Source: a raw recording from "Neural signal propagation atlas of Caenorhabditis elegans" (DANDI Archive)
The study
The authors activate single head neurons one at a time with a cell-sized two-photon spot, usually about every 30 s, while imaging calcium across the head, to ask how activity passes between neurons and how this compares with the anatomical wiring.

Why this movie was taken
It is one excerpt of many such recordings, made to build up a map over many neuron pairs; it was not chosen for what it shows. The animal is an immobilized, awake L4 larva, wild-type background (AML462), with nuclear GCaMP6s (brighter when calcium rises) and the light-activated actuator GUR-3/PRDX-2 in its neurons. Left: fluorescence; small spots are neuronal nuclei, much larger blobs probably are not neurons. Right: change from the first 7 s, orange up, blue down, saturating at ±78%, each frame averaged with the one before. A ring marks the laser's aim from 3 s before each pulse, red during it: RIVR at 7.7 to 8.2 s, an unidentified neuron at 38.5 to 39.0 s. Two volumes/s, 0 to 58.99 s; scale not recorded. Each frame is a maximum depth projection of about 25 planes, so depth is lost. Motion and bleaching are uncorrected; movement gives paired orange and blue edges, and a flash only during a pulse can be artefact.

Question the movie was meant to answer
Does calcium change in the targeted neuron or in other neurons around each stimulation, and if so where, when and in which direction?

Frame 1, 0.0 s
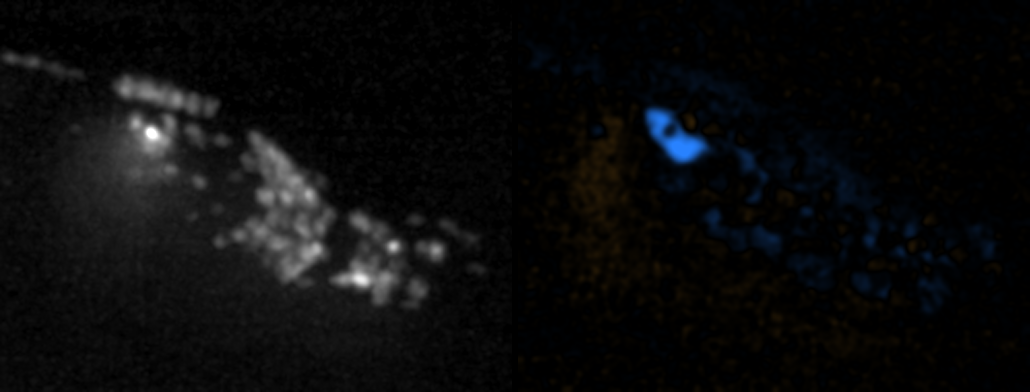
This is the head nervous system of *C. elegans*, where neuronal nuclei crowd into ganglia around the pharynx. The gap between the two main clusters is probably the nerve ring, a neuropil that nuclear GCaMP6s leaves dark. The beaded row at the other end is probably retrovesicular ganglion leading into ventral cord, which would put the nose toward the smaller cluster. These neurons signal largely through graded potentials, using chemical synapses, gap junctions and diffusing neuropeptides. Depolarization admits calcium, which GCaMP6s reports from the nucleus with some delay.

The two-photon pulse should drive GUR-3/PRDX-2 in RIVR, a head interneuron and motor neuron whose class is required for turns at the ends of reversals and is most active in ventral ones [PMC11326294]. The test is whether calcium rises there, and whether partners are excited, inhibited or unaffected.

No laser has fired yet, so this is the unstimulated state. The tissue around the brightest nucleus is far below its early average, many ganglion nuclei are slightly below theirs, and the haze behind is slightly above. A change shared by several tissues fits a different depth sample better than calcium moving in one cell, and this first volume has no predecessor to be averaged with, so it says little about neural activity.

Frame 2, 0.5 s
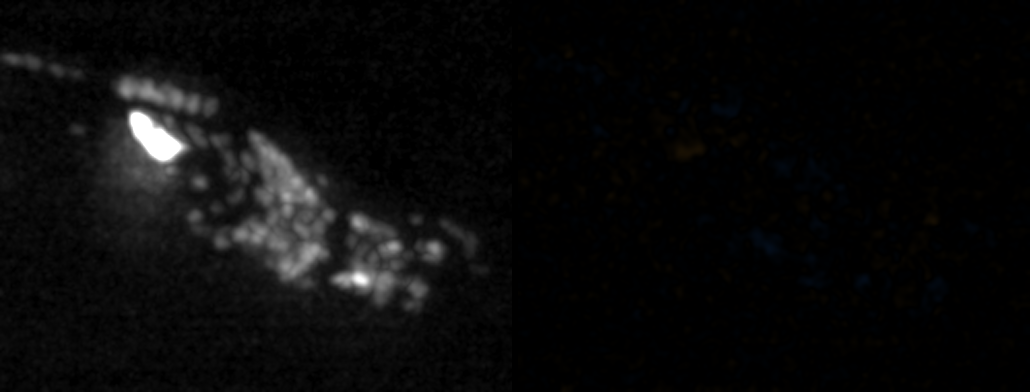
The neurons show no convincing calcium event here, and the network is at its unstimulated baseline more than seven seconds before RIVR is targeted. The large elongated body beside the beaded row goes from a small core to saturated within one volume. Several dim nuclei in the nearby ganglia appear at the same time and the diffuse haze behind it shrinks, so the two volumes probably sampled different depths. The change map, which averages them, is nearly flat: taken together they match the early average, and neither shows a calcium change.

The body spans several neuronal nuclei, so it is probably not a neuron. A coelomocyte, a scavenger cell of the body cavity, is a plausible guess, since coelomocytes often carry a fluorescent marker in transgenic worms, but nothing here identifies it. If so, its brightness would say nothing about neural activity. Elsewhere the ganglia sit close to average, giving a quieter reference for the coming pulse.

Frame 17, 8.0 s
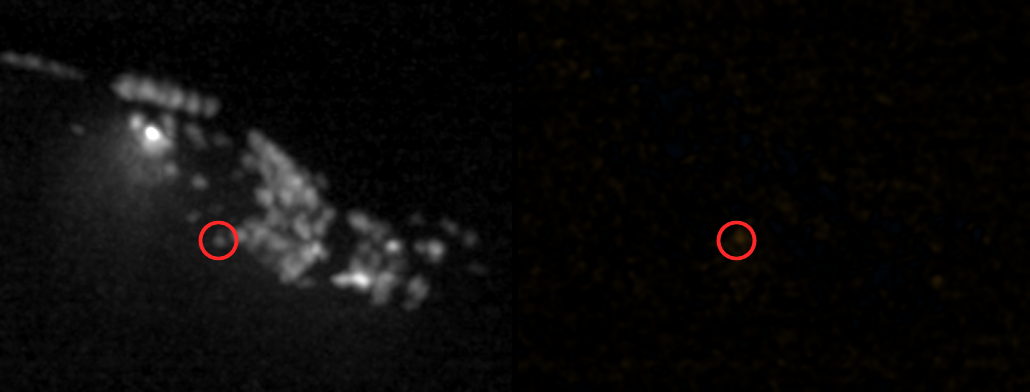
RIVR is now under the activating pulse, but it shows no clear calcium rise yet, and neither does any other neuron. The change map has only a faint increase inside the ring, no stronger than the earlier flicker. It comes with a weak, speckled rise across the field, some of it outside the ganglia, so stray laser light could explain it. The RIVR nucleus itself looks about as dim as at 7.0 s. GUR-3/PRDX-2 must first depolarize the cell, and calcium must then build up and reach nuclear GCaMP6s, so a real response could still develop over the next seconds.

Before the pulse, the ganglia stayed near baseline with no sustained event. The large body is saturated in the half-second volumes and reduced to a small core in the whole-second ones, so alternate volumes sample depth differently. This blinking is therefore not calcium activity, and RIVR should be compared only between matching volumes.

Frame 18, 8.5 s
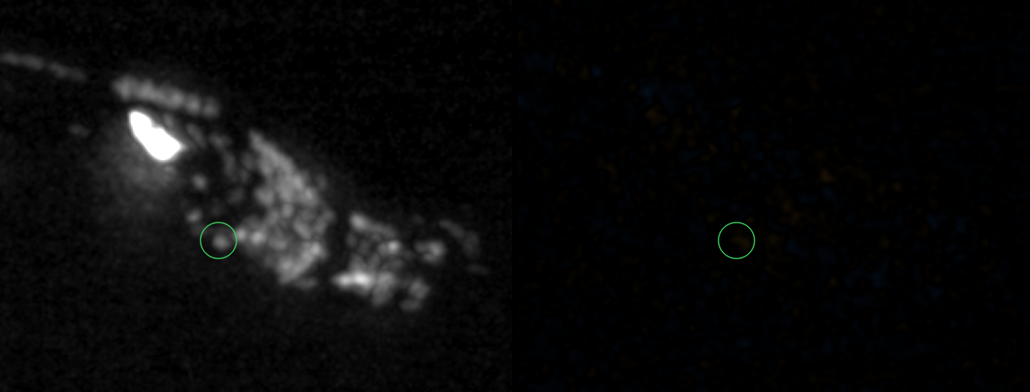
RIVR has still not produced a detectable calcium response, about 0.8 s after the pulse began and 0.3 s after it ended. Its nucleus looks brighter than at 8.0 s, but a neighbouring dim nucleus brightens with it and the large non-neuronal body reappears, so this is probably the volume-to-volume alternation in depth sampling. In the change map, which averages adjacent volumes and so largely cancels that alternation, RIVR shows only a faint speck, no stronger than those elsewhere.

The weak, field-wide rise seen during the pulse has faded now that the laser is off, which strengthens the stray-light explanation. No other ganglion neuron shows a coherent rise or fall, so there is no sign yet of excitation or inhibition in partners. A slow response remains possible: GUR-3/PRDX-2 may still be depolarizing RIVR, or its calcium may not yet have raised nuclear GCaMP6s above the noise.

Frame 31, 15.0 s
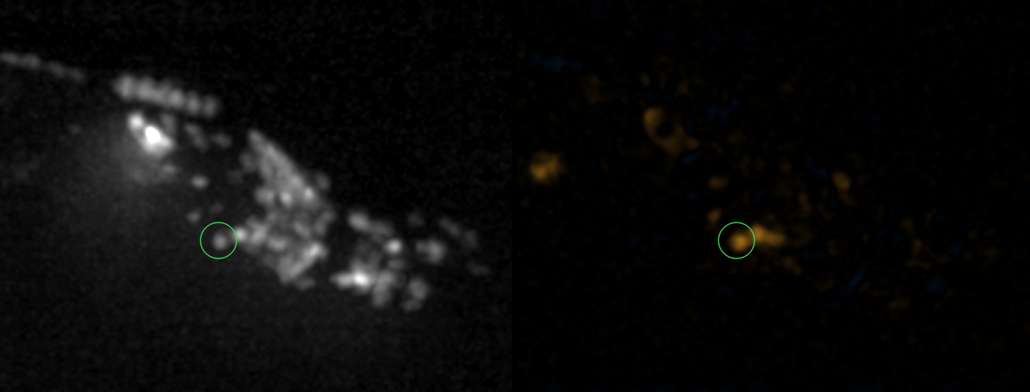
Three neurons around RIVR have risen one after another since the pulse, consistent with calcium entry spreading through a small local group. The first is the neuron just anterior to RIVR's immediate neighbour: it is distinct by 9.5 s, within 2 s of the pulse, and holds about a quarter to a third above baseline. The immediate neighbour follows from about 12 s and is the stronger by 14 s. RIVR itself rises last, from about 13 s, and is clearly above baseline at 15.0 s. All three changes outlast the laser by seconds, so none is a light flash.

The first responder could be driven by RIVR, directly by the laser's edge, or spontaneously. It lies beyond the silent neighbour in this projection, which does not favour simple laser spread, although depth is lost. RIVR's rise appears in both kinds of volume, but its size swings in step with the rim of the non-neuronal body, so depth drift inflates it at 15.0 s. Its lateness also means that nuclear calcium in RIVR cannot time when RIVR began to signal.

A rounded patch toward the body appears from 14.0 s, larger than a neuronal nucleus and probably not neuronal. No neuron shows sustained inhibition.

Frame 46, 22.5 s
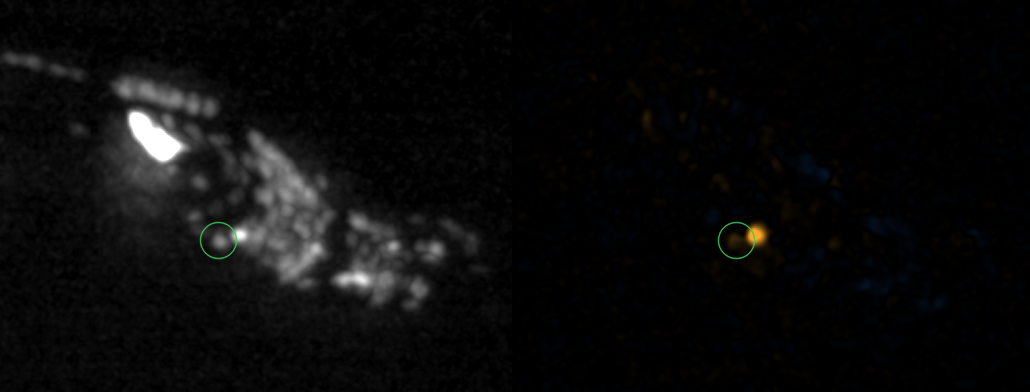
The neuron beside RIVR is now the dominant responder: its calcium has kept climbing and its nucleus is about twice as bright as before the pulse. The first responder, just anterior to it, has done the opposite: it faded from about 18 s and is back near its early level. Its rise was therefore transient while the neighbour's is growing, so the two cells follow separate time courses rather than sharing one signal.

RIVR stays moderately raised. Between 17.5 and 22.5 s, in volumes that sample depth alike, its nucleus holds about 45% above its early level. Its excess flares at 19 s and drops at 20 s along with the rim of the non-neuronal body, so these swings are probably drift, but the level beneath them is likely to be calcium. The rounded body-side patch has switched off again after about 6 s.

The neighbour's continued climb almost 15 s after the pulse could reflect sustained depolarization, slow peptide or network input, or spontaneous activity; one pulse cannot separate these. Faint decreases among anterior neurons are patchy and fluctuate, fitting bleaching or movement better than inhibition.

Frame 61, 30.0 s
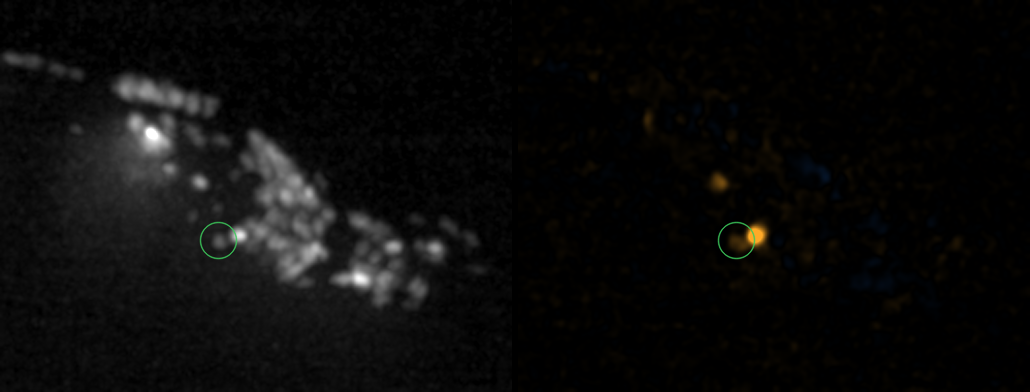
A second, isolated neuron between RIVR and the non-neuronal body is now gaining calcium, while RIVR's bright neighbour holds a high plateau at a little over twice its early brightness. The isolated neuron brightened briefly between about 14 and 18 s, sank back to only weakly above baseline, then became distinct by 27.5 s and strongest at 30 s. It rises in both kinds of volume and brightens as the non-neuronal body shrinks from its size at 24 to 25 s, so the drift that affects that body does not readily explain it. This main rise starts nearly 20 s after the pulse. It could reflect slow peptide or multi-step network input, but spontaneous activity is at least as likely.

The neighbour's sustained signal suggests prolonged depolarization, though its change is near saturation on the map, which may hide further growth. RIVR's excess rebounded at 24 to 25 s and weakened again by 30 s, tracking the non-neuronal body, yet it remains above its early level when similar depths are compared. A modest real response in RIVR is therefore likely, with drift superimposed. The first responder stays at its early level. No neuron shows sustained inhibition.

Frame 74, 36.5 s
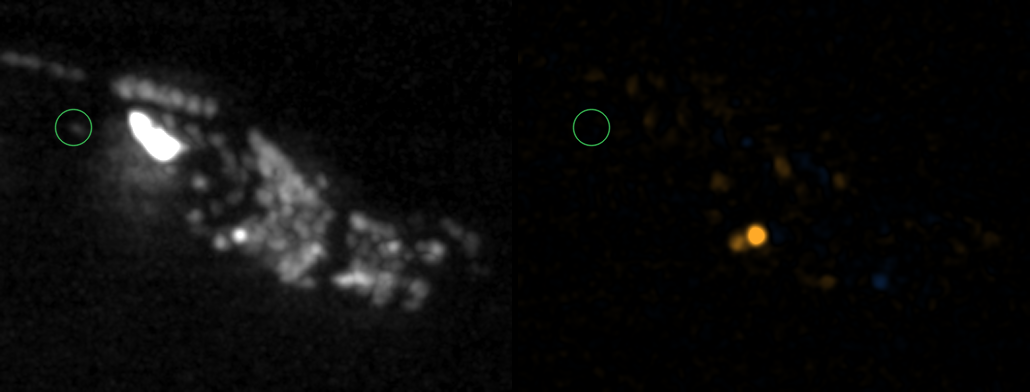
RIVR's neighbour still holds high nuclear calcium about 28 s after the pulse began, so the network has not returned to baseline before the next stimulation. Its signal persists through depth shifts and looks stronger at 36.5 s than at 34.5 to 35.5 s in like-sampled volumes. Such a long plateau suggests maintained depolarization, but whether RIVR's activation caused it or it arose spontaneously remains open.

Two neurons have moved the other way. The first responder, just anterior to the neighbour, has slipped to 15 to 20% below its early level. A bright nucleus in the anterior ganglion has been dimming since about 30 s and is now some 15% down in both kinds of volume, while other bright nuclei barely change. Both falls begin more than 20 s after RIVR's pulse, so they are not evidence of evoked inhibition.

The isolated neuron's excess has wavered since 30 s. At 32 s it falls while RIVR and the non-neuronal body brighten; at 33 s all three reverse. Such swings fit small depth shifts on top of a sustained rise. RIVR stays modestly raised. The laser is now aimed, but not firing, at a dim nucleus on the body side of the non-neuronal body. It shows no change from its early average, a quiet though faint starting point.

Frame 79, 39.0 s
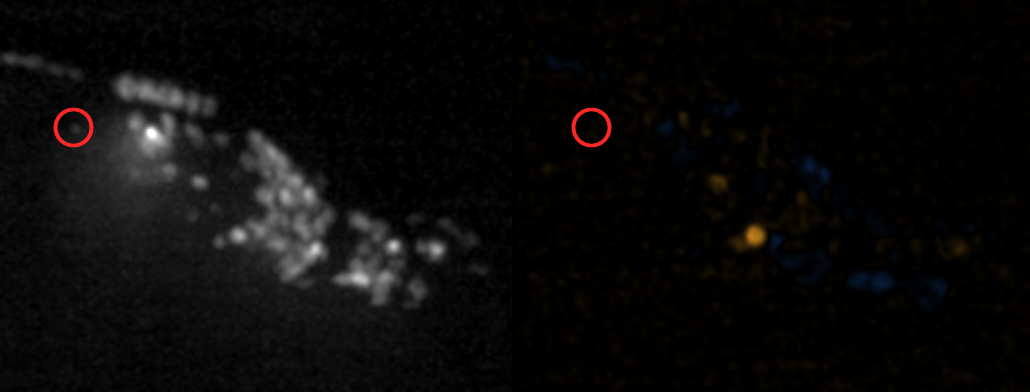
The newly targeted neuron shows no detectable calcium response during its pulse; its nucleus stays as dim as before, with no change inside the ring. A faint, field-wide rise around 38.0 to 38.5 s extends well outside the ganglia and has faded by 39.0 s, so stray laser light is likelier than neural activity. As with RIVR, calcium may need seconds to build up in the nucleus.

RIVR's neighbour is leaving its long plateau: it holds through 38.0 s, slips at 38.5 s and is clearly dimmer at 39.0 s than in the like-sampled volumes at 37.0 and 38.0 s. The coincidence with the pulse suggests inhibition, but RIVR dims too, anterior decreases strengthen and the non-neuronal body shrinks, so a depth shift probably contributes. Calcium may also be falling as a spontaneous or RIVR-evoked depolarization ends. The isolated neuron stays modestly above baseline. Whether the neighbour's fall persists should help separate drift from real calcium loss.

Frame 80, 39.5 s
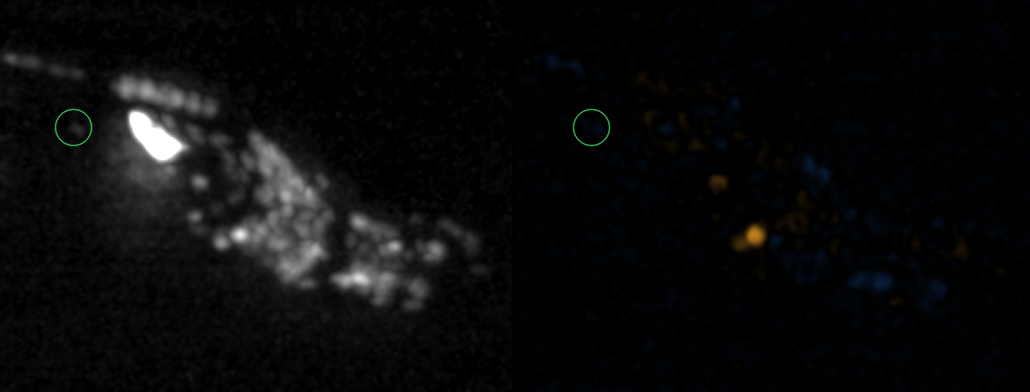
The newly targeted neuron still shows no calcium response, 1 s after its pulse began and about 0.5 s after it ended. Its nucleus remains barely visible, and the trace of decrease inside the ring is no stronger than flicker elsewhere. RIVR's earlier pulse also left no clear early signal, so a delayed rise remains possible.

RIVR's neighbour has not continued to fall: its nucleus is bright and its excess is about the same as at 39.0 s or slightly stronger. RIVR regains a little excess beside it while some anterior decreases weaken. This shared, partial reversal favours a small depth shift for at least part of the 39.0 s dip and weakens the case for inhibition by the second pulse, although a slow calcium decline could continue beneath it. The isolated neuron remains modestly raised.

The non-neuronal body's return and the brighter RIVR nucleus fit the usual alternation in depth sampling, not new calcium activity.

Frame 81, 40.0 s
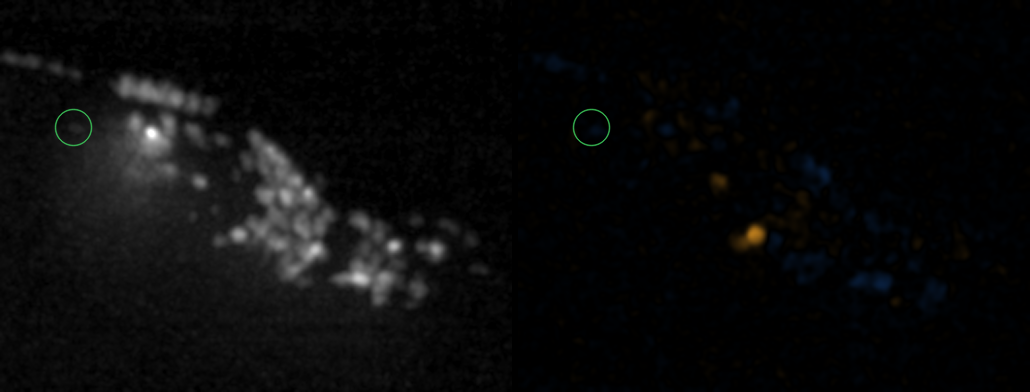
The newly targeted neuron still shows no calcium rise, 1.5 s after its pulse began: its nucleus stays barely visible, and the faint decrease inside the ring is no stronger than the flicker elsewhere. Nuclear calcium in RIVR rose no faster after its own pulse, so a slow response is still possible.

RIVR's neighbour keeps nuclear calcium well above its early level, and its excess is about the same as at 39.5 s. The dip at 39.0 s has therefore not grown into a continuing fall, which further weakens the case for inhibition by the second pulse, though a slower decline could still be starting. RIVR and the isolated neuron remain modestly raised, with small changes within their usual flicker. The faint anterior decreases remain patchy.

RIVR and its neighbour look dimmer in this volume just as the non-neuronal body vanishes and nuclei beside it become visible. That is the alternating depth sampling, not neurons switching off or on.

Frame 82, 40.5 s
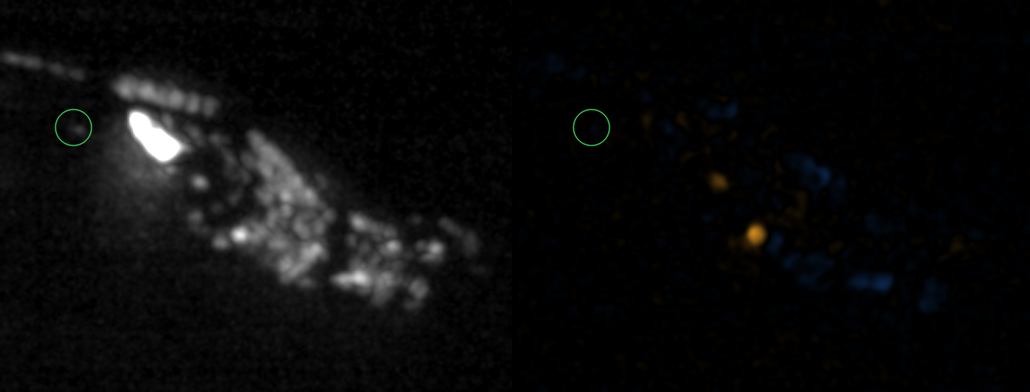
The newly targeted neuron still has no detectable calcium response 2 s after its pulse began. Its nucleus is slightly easier to see than at 40.0 s, but the change map, which averages adjacent volumes, shows no rise, and the trace of decrease inside the ring has faded. That decrease was therefore flicker, not inhibition.

RIVR's neighbour keeps its raised nuclear calcium, with about the same excess, so its long activation outlasts the second pulse. RIVR loses much of its small excess while the non-neuronal body's rim is low, which fits a depth shift better than a calcium fall in RIVR. The decrease on the neighbour's anterior side is the first responder, which had already sunk below its early level by about 33 s. The isolated neuron remains modestly raised.

The anterior decreases persist at similar strength, clearest at the bright anterior nucleus, which is about 20% down. Its fall began before this pulse and continues at the same slow pace, so it is not a synaptic response to it. Other bright nuclei have hardly dimmed, so general bleaching does not explain it.

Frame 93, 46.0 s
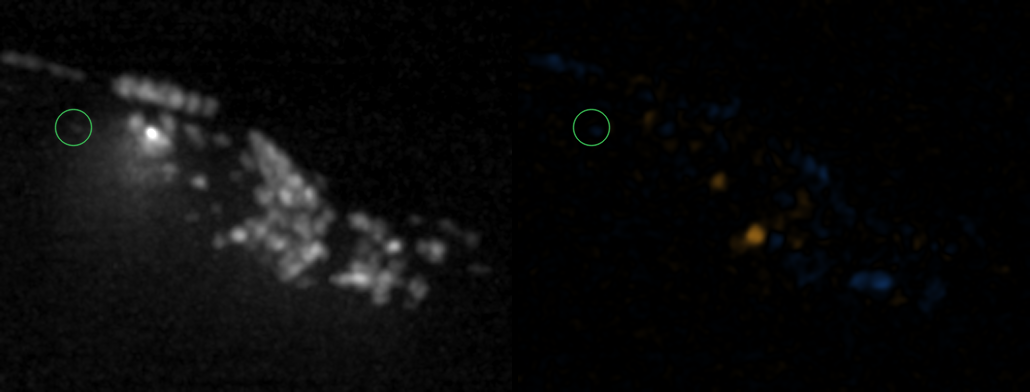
The newly targeted neuron has still not responded 7.5 s after its pulse began: its nucleus stays faint, and the speck of decrease inside the ring at 46.0 s is within flicker. At the same delay after RIVR's pulse, sustained rises had already appeared in RIVR and beside it, so a slow response here is becoming less likely, although so dim a nucleus could hide a small one.

RIVR's neighbour brightens again by 41.5 s and stays high through 44.0 s, then dims at 45.0 and 46.0 s in like-sampled volumes. That recovery argues against abrupt inhibition by the second pulse. RIVR and the isolated neuron also lose brightness toward 46.0 s and the non-neuronal body shrinks, so a depth shift deepens the dip. Volumes that swing least show the neighbour drifting down too, from more than twice its early brightness before this pulse to about 1.7 times, so its long calcium plateau is probably starting to decay.

The bright anterior nucleus is now about a quarter below its early level. It has fallen steadily since about 30 s, with no brightening beside it to suggest movement, so real calcium loss is likely. The fall began well before the second pulse and is not evoked by it.

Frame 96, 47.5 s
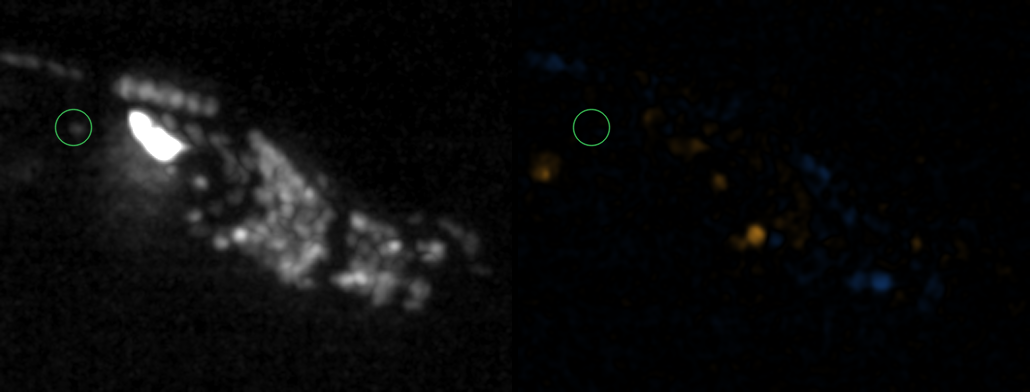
A rounded patch of tissue on the body side of the targeted neuron brightens, but the targeted neuron itself still shows no calcium response 9 s after its pulse began. The patch is faint at 46.5 s and clear by 47.0 to 47.5 s, too late to be a laser flash. It is broader than a neuronal nucleus, so it is probably non-neuronal, perhaps gut or other body tissue. It lies in the same place as the patch that followed RIVR's pulse. Both times it brightened in either kind of volume, more than doubling without moving, which fits a transient signal in one structure better than drift. It followed the two pulses by about 6 and 8 s, but two events do not establish a stimulus response.

RIVR's neighbour remains raised, now at about half its peak excess, and shows no recovery since 46.0 s in matching volumes, as expected if its plateau is decaying. RIVR regains a little as the non-neuronal body's rim brightens, while the isolated neuron weakens: the earlier pattern of depth drift. The bright anterior nucleus continues its slow decline, now nearly 30% down, with no step at the second pulse.

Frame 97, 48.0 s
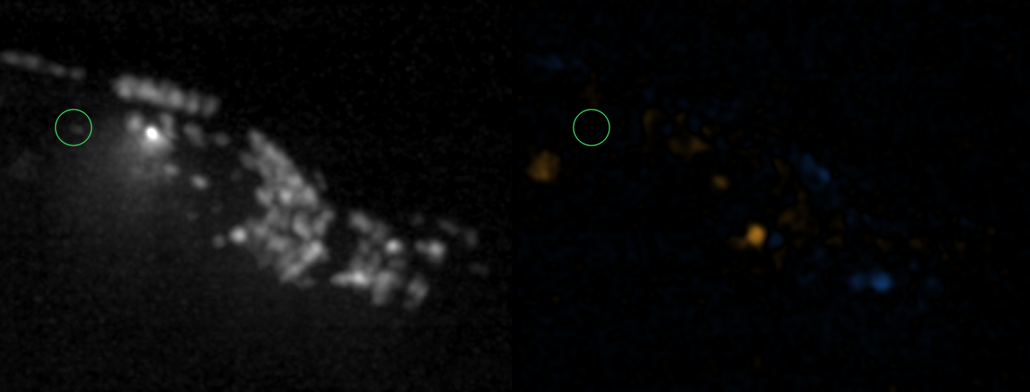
Little changes in the network over this half second. The targeted neuron still shows no calcium rise 9.5 s after its pulse began: its nucleus is barely visible, and the change map is flat inside the ring. RIVR's neighbour keeps its calcium plateau with about the same excess. RIVR and the isolated neuron remain weakly raised. The neighbour and RIVR look dimmer than at 47.5 s, but the non-neuronal body has shrunk to a small core and nuclei beside it have appeared, so this is the usual alternation in depth sampling.

The body-side patch persists and is now faintly visible in the fluorescence as a broad, diffuse area, which supports non-neuronal tissue over a responding neuron.

Decreases along the ventral cord and in the main ganglion ease slightly, as drift would predict. The strongest anterior decrease persists at one bright nucleus. A real calcium fall there is possible, but it predates this pulse, so it is not evidence of evoked inhibition.

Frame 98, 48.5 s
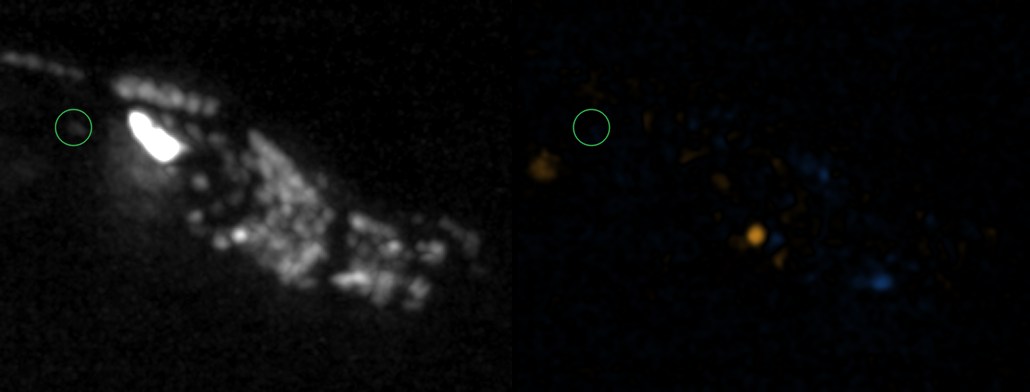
The newly targeted neuron still shows no calcium rise 10 s after its pulse began: its nucleus is as faint as before and the change map is essentially flat inside the ring. By this delay after RIVR's pulse, the rise beside RIVR was building, so a comparable slow response here looks unlikely, though a small one could be hidden.

RIVR's neighbour keeps its raised calcium, with its excess equal or slightly stronger, while the isolated neuron and the tissue around the non-neuronal body lose some of theirs. Persistence through that shift again favours sustained calcium in the neighbour over drift. A small, dim nucleus on the neighbour's anterior side, next to the first responder, has begun to rise since about 48 s. It is too faint and too new to tell calcium entry from movement.

RIVR's nucleus looks brighter only as the non-neuronal body reappears, the usual depth alternation; its excess does not grow. The ventral cord decrease has largely cleared, as drift would predict. Anteriorly, the decrease now centres on the one bright nucleus, about 30% down, where a spontaneous calcium decline is likely but not evoked inhibition. The body-side patch persists, slightly weaker.

